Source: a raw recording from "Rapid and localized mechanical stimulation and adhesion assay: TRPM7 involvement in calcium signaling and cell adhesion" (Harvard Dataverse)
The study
The authors vibrate a glass probe on a soft gel beside single human umbilical vein endothelial cells (HUVECs) and record intracellular calcium. One series varies the gel coating to vary adhesion; another compares TRPM7 siRNA with non-targeting siRNA.

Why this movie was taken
It is one of many recordings in the coating series, not chosen for what it shows. The 20 kPa polyacrylamide gel is untreated (no crosslinker, no fibronectin); no siRNA. Left: DIC. Right: same field, YPet/ECFP ratio of the Cameleon calcium sensor, log scale: blue <=1.5, cyan 2.0, green 2.7, yellow 3.7, red >=5 (higher = more calcium). Brightness follows sensor fluorescence; colour in dim areas is unreliable. 40x widefield, 37 C, about 0.4 µm per pixel (inferred). 19 uneven frames over 448 s: five at 30 s intervals (0-120 s), a pause, then from 223 s every 4-11 s to 298 s, then every 30 s. The stimulus (about 207 Hz, probe about 6 µm from the cell edge, then lifted) falls between frames 5 and 6 and is not filmed; probe position is not logged. Fluorescence is smoothed and background-subtracted, without bleach or drift correction.

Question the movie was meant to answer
Does the cell's calcium signal differ before and after the stimulus on an uncoated gel, and if so where and for how long?

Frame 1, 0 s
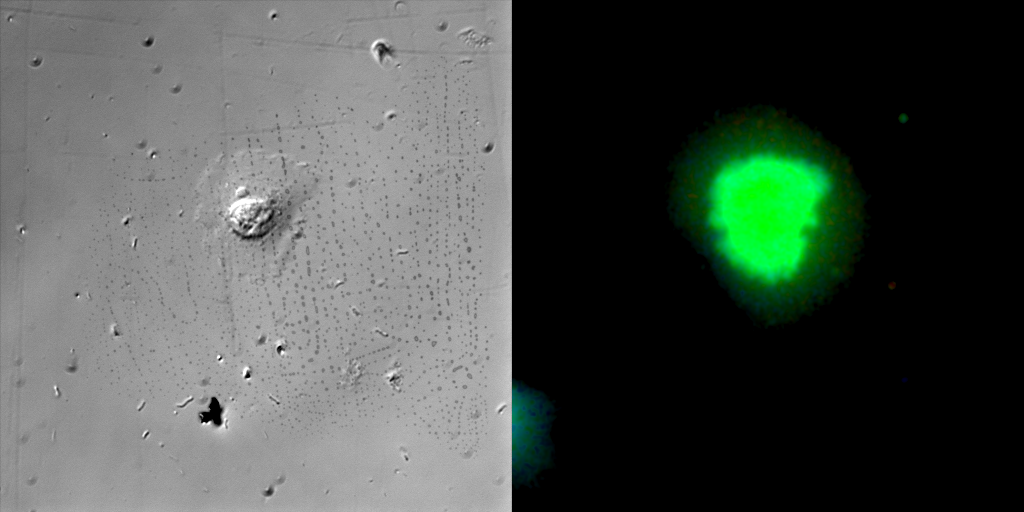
This is a single endothelial cell, of the type that lines blood vessels and reads mechanical force partly through calcium. At rest, pumps in the plasma membrane and ER keep cytosolic calcium near 100 nM, against millimolar levels outside and a large ER store. In endothelial cells generally, force can open stretch-sensitive channels, possibly including TRPM7, or trigger IP3-driven release from the ER. Pumps then clear the rise within seconds to minutes. When calcium binds Cameleon, its ECFP and YPet draw together and the FRET ratio climbs. The experiment asks whether gel vibration can still reach this machinery when no fibronectin has been supplied for integrins to grip.

The cell has nonetheless attached and spread: a thick, granular central body, probably holding the nucleus and most organelles, sits within a thin, ragged lamella about 50 µm across. It probably holds on through adsorbed serum proteins or matrix it secreted itself, perhaps weakly. A small rounded bulge on the body could be a bleb.

The ratio is nearly uniform at about 2.5–2.7, with no hotspot or wave, which fits a quiet baseline, though one frame cannot exclude slow oscillation. The slightly lower rim may reflect thin cytoplasm and background subtraction rather than less calcium.

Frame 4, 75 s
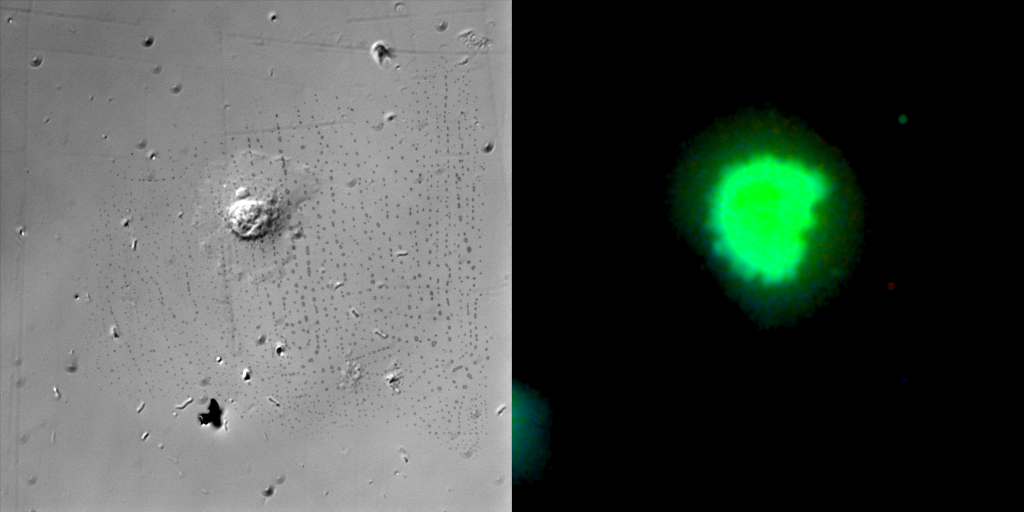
The cell holds its calcium close to baseline over the first four samples, about 90 s by the stated 30 s spacing. The ratio stays near 2.6 over the thick centre, with no spike, wave or local flash, so leak into the cytosol and pumping out of it are probably near balance. This weakens the case for large spontaneous oscillations, though a transient shorter than the sampling gap could be missed.

The ratio does drift down slowly, by about 3% at the centre and 4% in the thinner cytoplasm. Calcium may be settling a little. YPet bleaching faster than ECFP would look the same, although other cells in this series hold their ratio almost flat over the same baseline. A post-stimulus rise will have to be judged against this downward slope.

The lamella's area barely changes; its edge only shifts locally by about a micrometre, probably small-scale actin ruffling, so the cell's grip on the uncoated gel, whatever its strength, is stable. The small bulge also persists almost unchanged; blebs usually retract within a minute or two (PMC4632591), so an actively cycling bleb now looks less likely.

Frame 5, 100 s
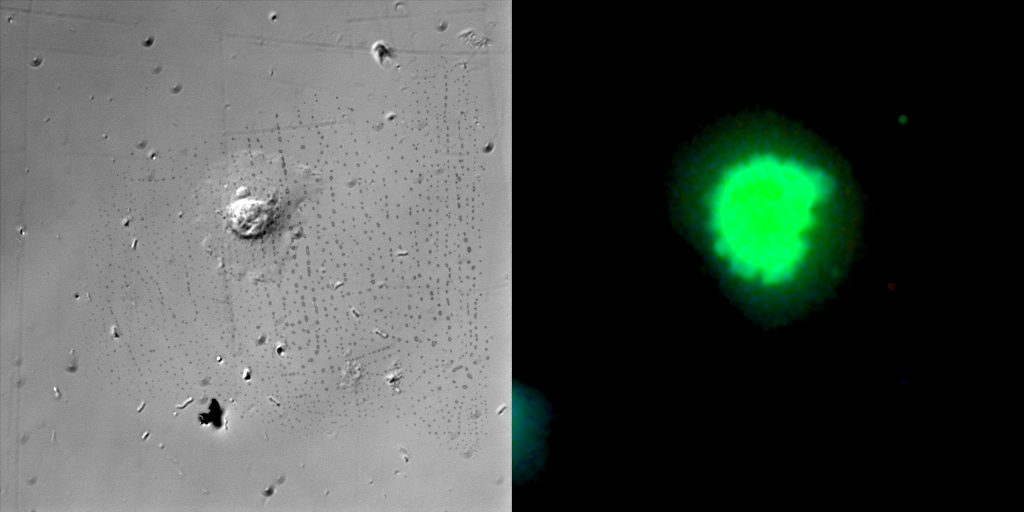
The cell ends its unstimulated period with calcium still at rest. By the stated schedule this fifth sample is at about 120 s, the last before the vibration. The body reads about 2.5, marginally higher over its thick centre, and no local rise begins anywhere, so five baseline samples agree on a quiet cell. The slow decline is nevertheless steady, about 4% over the 120 s, and larger than the scatter between samples. Slowly settling calcium or bleaching could cause it.

The thin margin continues to rearrange slightly. The sensor-filled edge extends a little at one corner, and small lobes and notches sharpen along the opposite side, reaching out by about a micrometre, while the granular body and its bulge stay put. This is probably local actin-driven ruffling or small adhesions letting go, which would fit a weak grip on uncoated gel, but focus could contribute. Calcium does not visibly change with it. The lower ratio in the new lobe lies in thin, dim cytoplasm and probably does not mean lower calcium.

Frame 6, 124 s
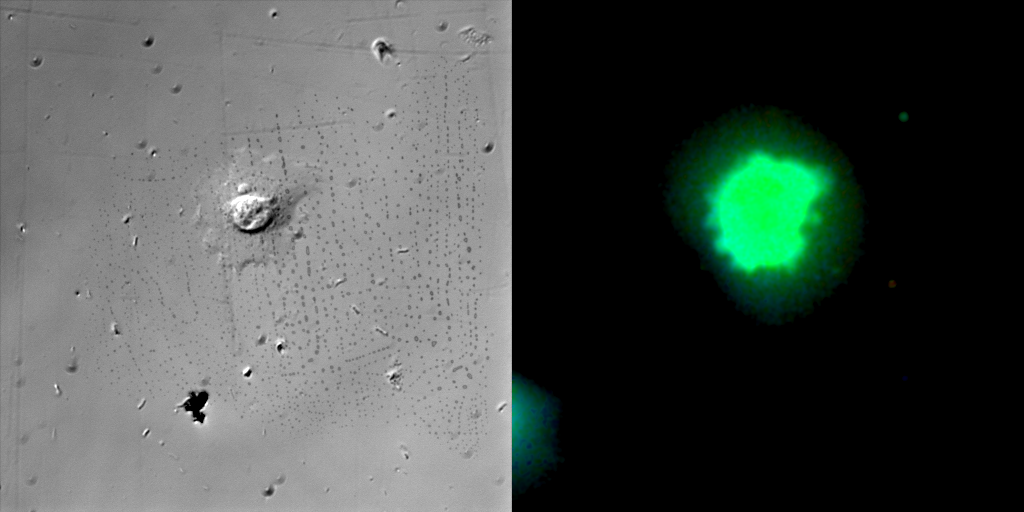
The cell has now been vibrated: this is the sixth sample, at about 223 s on the stated schedule, and calcium is not elevated. The thick centre reads slightly under 2.5 and the rest of the cell about 2.4, which is where the steady baseline decline would have brought it. Imaging resumed as soon as the probe was lifted, so a sustained rise looks unlikely; only a transient that pumps cleared before this sample could have been missed.

The margin has changed more than the calcium. On the side away from the bulge, the lamella has drawn in by about 4 µm and now ends in a sharper, scalloped edge; the central body has a smoother outline and darker DIC shading, as if more rounded, and has moved slightly away from that edge. Probably weak adhesions let go and actomyosin tension pulled the edge inward between better-held points. New faint marks lie on the gel about 8–16 µm outside the old margin on this same side, and loose debris further out has been shifted or swept away. The probe therefore probably came down on that side, and probe contact or vibration is a likely cause of the retraction, although the edge was already rearranging. The bulge persists, so the cell remains largely attached.

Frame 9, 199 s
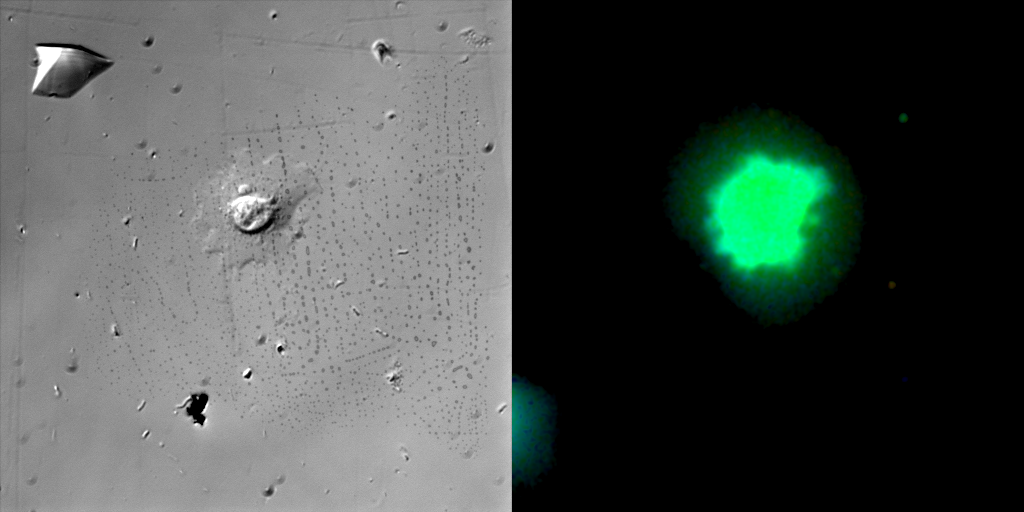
The cell keeps its calcium at rest through the first 25 s of post-stimulus sampling, to about 248 s on the stated schedule. The body reads about 2.4, with no rise or wave. One sample showed a raised ratio at one margin and a lowered ratio at the opposite one, gone by the next. A brief shift between the YPet and ECFP exposures explains that pairing better than opposite calcium changes, because the out-of-focus light around the cell and a separate fluorescent patch changed with it. A large faceted object, probably debris, appeared about 55–60 µm from the cell's edge in that same sample and may have jolted the field, yet no calcium rise followed.

The retracted edge does not recover: it stays scalloped and creeps in by about another micrometre, while the rest of the lamella stays spread. Adhesions released on that side have therefore not re-formed, and the retraction is real rather than a focus effect. The body and bulge persist, so the cell has kept its hold elsewhere on the gel. Fully fibronectin-coated cells can respond with a rise lasting about 20 s, which this sampling should have caught; a briefer one completed before imaging resumed remains possible.

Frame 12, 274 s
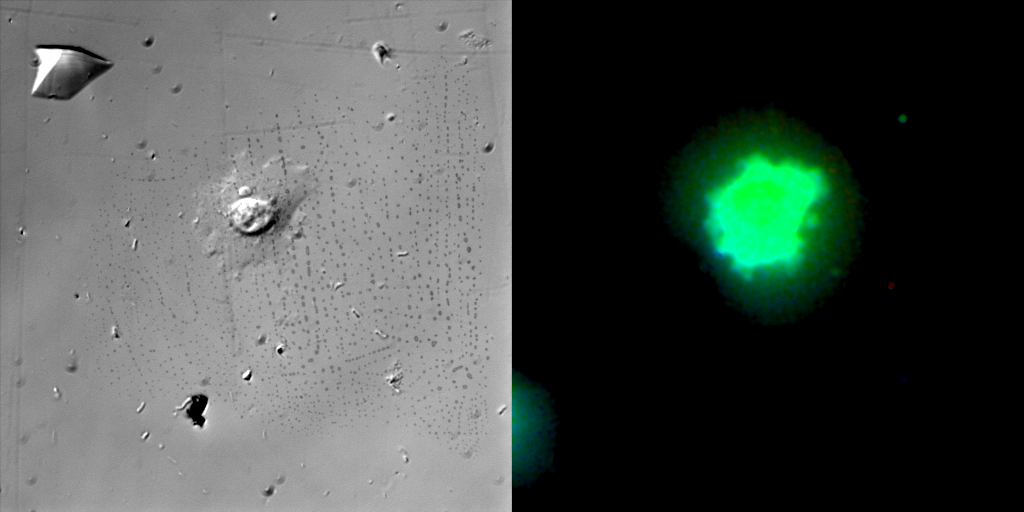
The cell stays near resting calcium through roughly another half minute of close sampling, to about 278 s on the stated schedule. Its ratio holds near 2.4, with no wave or focal rise, so influx and pumping still appear balanced. One sample, at about 268 s, reads some 3–4% higher across the whole cell, about 2.5 at the thick centre, and is largely reversed 10 s later. It could be a small cell-wide calcium flicker, but so slight and uniform a change in one sample could also come from focus or exposure. With samples about 10 s apart, a delayed response lasting tens of seconds would probably have shown.

The thinner periphery reads slightly lower than the centre, making that contrast a little clearer. Calcium could be marginally lower there, but thin cytoplasm or uneven bleaching is a likelier cause. The lowest ratio, at one scalloped edge, is paired with a faintly raised opposite fringe, as in the earlier misregistration, and is not a local calcium signal.

The lamella, body and bulge keep their positions to within about a micrometre, and a small lobe pushes out about 2 µm from the edge that had retracted. The cell's grip therefore remains adequate, with no sign of progressive detachment after vibration.

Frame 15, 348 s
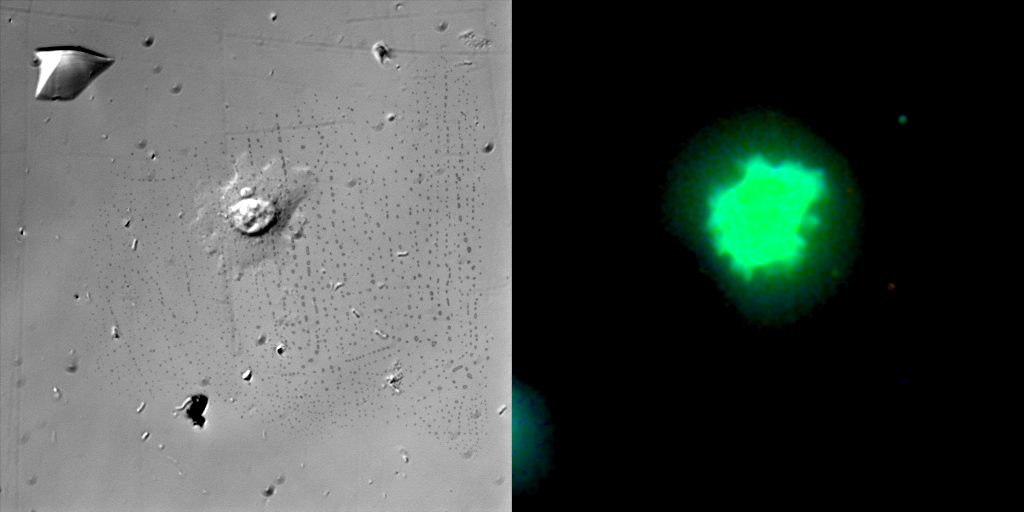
The cell stays at resting calcium as sampling slows again, reaching about 328 s on the stated schedule, some 105 s after the first post-stimulus sample. The body reads about 2.4, with no spike, wave or focal rise, so leak and pumping probably remain balanced. A late, sustained response, such as store-operated entry following ER release, now looks less likely, although 30 s gaps could hide a brief transient.

The stronger centre-to-edge contrast I described earlier has not lasted: the ratio is now more even across the cell, and the low patch at the scalloped edge has gone. That supports channel misregistration or thin cytoplasm over locally lower calcium.

The lamella keeps most of its outline, but beside the bulge its edge has begun to give way. There a shallow notch draws in by about 1 µm, a thick ridge gathers along it, and the body and bulge edge away from it by nearly as much. Actomyosin tension is probably starting to peel this stretch of margin off the gel. The body looks more granular and its bulge slightly smaller; the bulge may be slowly retracting, but a focus shift explains both at least as well.

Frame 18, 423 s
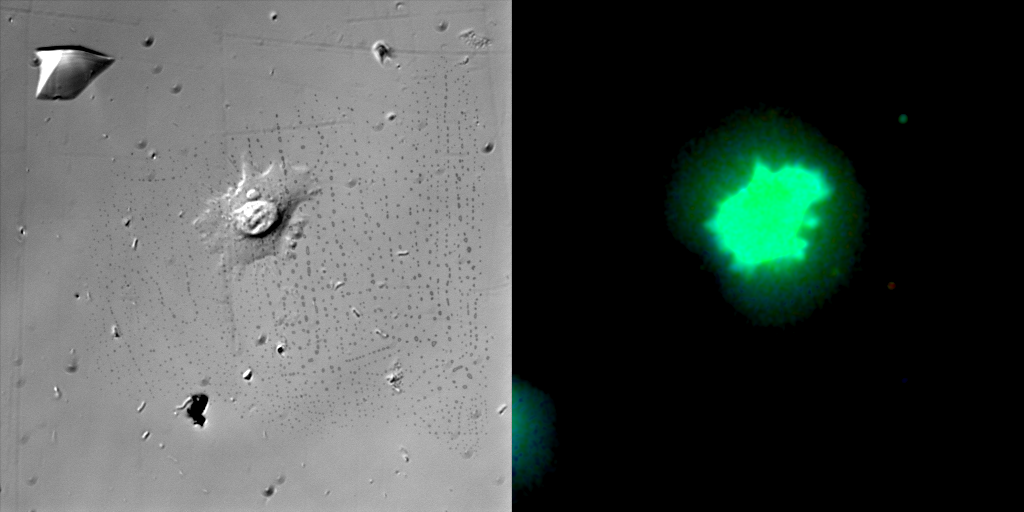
The cell is now pulling in its margin while calcium stays at rest, to about 418 s on the stated schedule. The lamella draws in by 3–5 µm along the flank beside the bulge, its edge becoming straighter or concave between pointed corners as the notch deepens, while the opposite flank extends by up to about 2 µm. This is the pattern expected when actomyosin tension pulls the membrane between a few firmer adhesions as weaker ones let go. The body and bulge also shift, by about 1.5 and 3 µm, away from the retracting flank while nearby debris stays put, so the cell is really moving, not just changing focus. My earlier finding of no progressive detachment therefore no longer holds at this margin, though most of the cell remains attached. Retraction on one flank with slight advance on the other may be ordinary motility rather than a delayed effect of vibration.

The body reads about 2.35, slightly lower again, so no calcium rise accompanies the contraction; bleaching or settling calcium could explain the drift. One intermediate sample showed a raised side opposite a lowered one, again probably misregistration. The bulge persists, weakening my suggestion that it was retracting.

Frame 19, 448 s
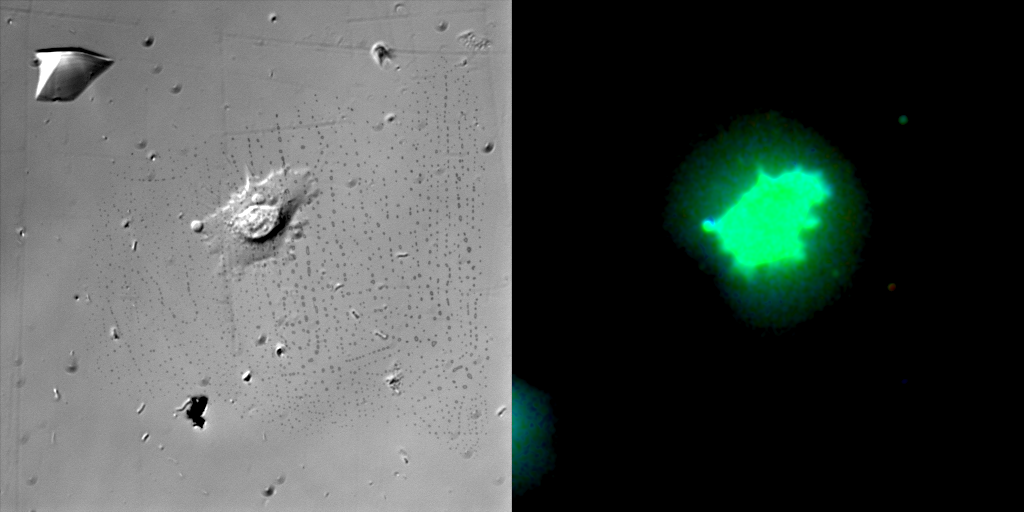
The cell keeps contracting at its margin and has pushed out a new bleb, with calcium still at rest at the last sample. A sphere about 5 µm wide now sits on one pointed corner of the lamella, where none was visible one sample earlier. It contains Cameleon and joins the cell by a narrow neck, so it is cell-derived, not debris. The adjoining edge has drawn in by about another 3 µm into a straighter, concave line, and the body has shifted a little over a micrometre and become smoother. Actomyosin tension probably raised pressure and drove cytoplasm out where membrane had come off the cortex; a retracting tip rounding up could look similar.

The bleb's side-by-side high and low ratios probably reflect movement between the YPet and ECFP exposures, so they cannot show whether calcium rises there, as it does in expanding blebs of carcinoma cells (PMC7817837). The body reads about 2.35, against 2.65 falling to 2.55 before the stimulus; that difference is a slow decline already under way, not a response. A rise too brief to reach the first post-stimulus sample remains possible. The late contraction cannot be tied to the stimulus.

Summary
A resting endothelial cell keeps cytosolic calcium low by balancing leak against pumps in the plasma membrane and ER. Force can upset that balance by opening channels or releasing ER calcium. In this cell, Cameleon's ratio over the thick centre slid from 2.65 to 2.55 through the five baseline samples (0–120 s on the stated schedule; labels 0–100 s). It was about 2.46 at the first post-stimulus sample (about 223 s; label 124 s), on the same slope, and about 2.35 by 448 s. Bleaching could explain the decline, but other cells in the series kept a nearly flat baseline, so slowly settling calcium is at least as likely.

The cell's shape changed more than its calcium. After the pause, the side away from the bulge had drawn in by about 4 µm and did not recover. From about 290–330 s the margin beside the bulge began to give way; by 448 s it had retracted by up to 7 µm, the opposite flank had advanced slightly, the body had shifted, and a sphere about 5 µm wide, probably a bleb, had formed at one corner. Weak adhesions yielding to actomyosin tension would explain this.

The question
The cell showed no calcium rise attributable to the stimulus, so there is no responding region or duration to report. The ratio is lower afterwards only because it was already falling. The one upward departure, 3–4% across the whole cell in a single sample (about 268 s), is too small to call a response. Vibration was unfilmed, but imaging resumed as soon as the probe was lifted. In other recordings of the series, a fully fibronectin-coated cell, a 5% fibronectin cell and one uncoated cell already showed a local rise in the first post-stimulus sample, lasting about 20 s or more. A rise like theirs should have been caught here; a briefer one could have been missed. Two further uncoated cells showed no clear rise. This handful of cells cannot prove that poor adhesion prevented a response, especially as one uncoated cell did respond.

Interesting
First, the margin on one side retracted during the unfilmed pause without a detected calcium rise. New marks on the gel and displaced debris suggest the probe came down on that side, so I think contact or vibration loosened it, moderately confidently. Two of the three other uncoated cells I compared also lost area across their pause. Probe placement without vibration would test this.

Second, the margin beside the bulge contracted late, again without a visible calcium rise (about 290–448 s). Rho kinase can sustain myosin activity at constant calcium (PMC12650322). I am fairly sure of the retraction, but unsure of its driver or any link to vibration. Unstimulated controls, a Rho-kinase inhibitor and a RhoA sensor would test both.

Third, a sensor-filled sphere appeared at a lamella corner within one 30 s interval. It could be a pressure-driven bleb or a retracting tip rounding up; I favour a bleb, moderately. Its mixed ratios are probably motion between exposures. Second-scale imaging of membrane and actin, with and without blebbistatin, would separate these.

Fourth, the bulge on the body lasted all 448 s and moved with it, unlike a typical cycling bleb. It could be a stalled bleb, a vacuole or an attached fragment; I cannot say which. Confocal stacks with membrane and actin markers would show whether it is continuous with the cytoplasm and has a cortex.

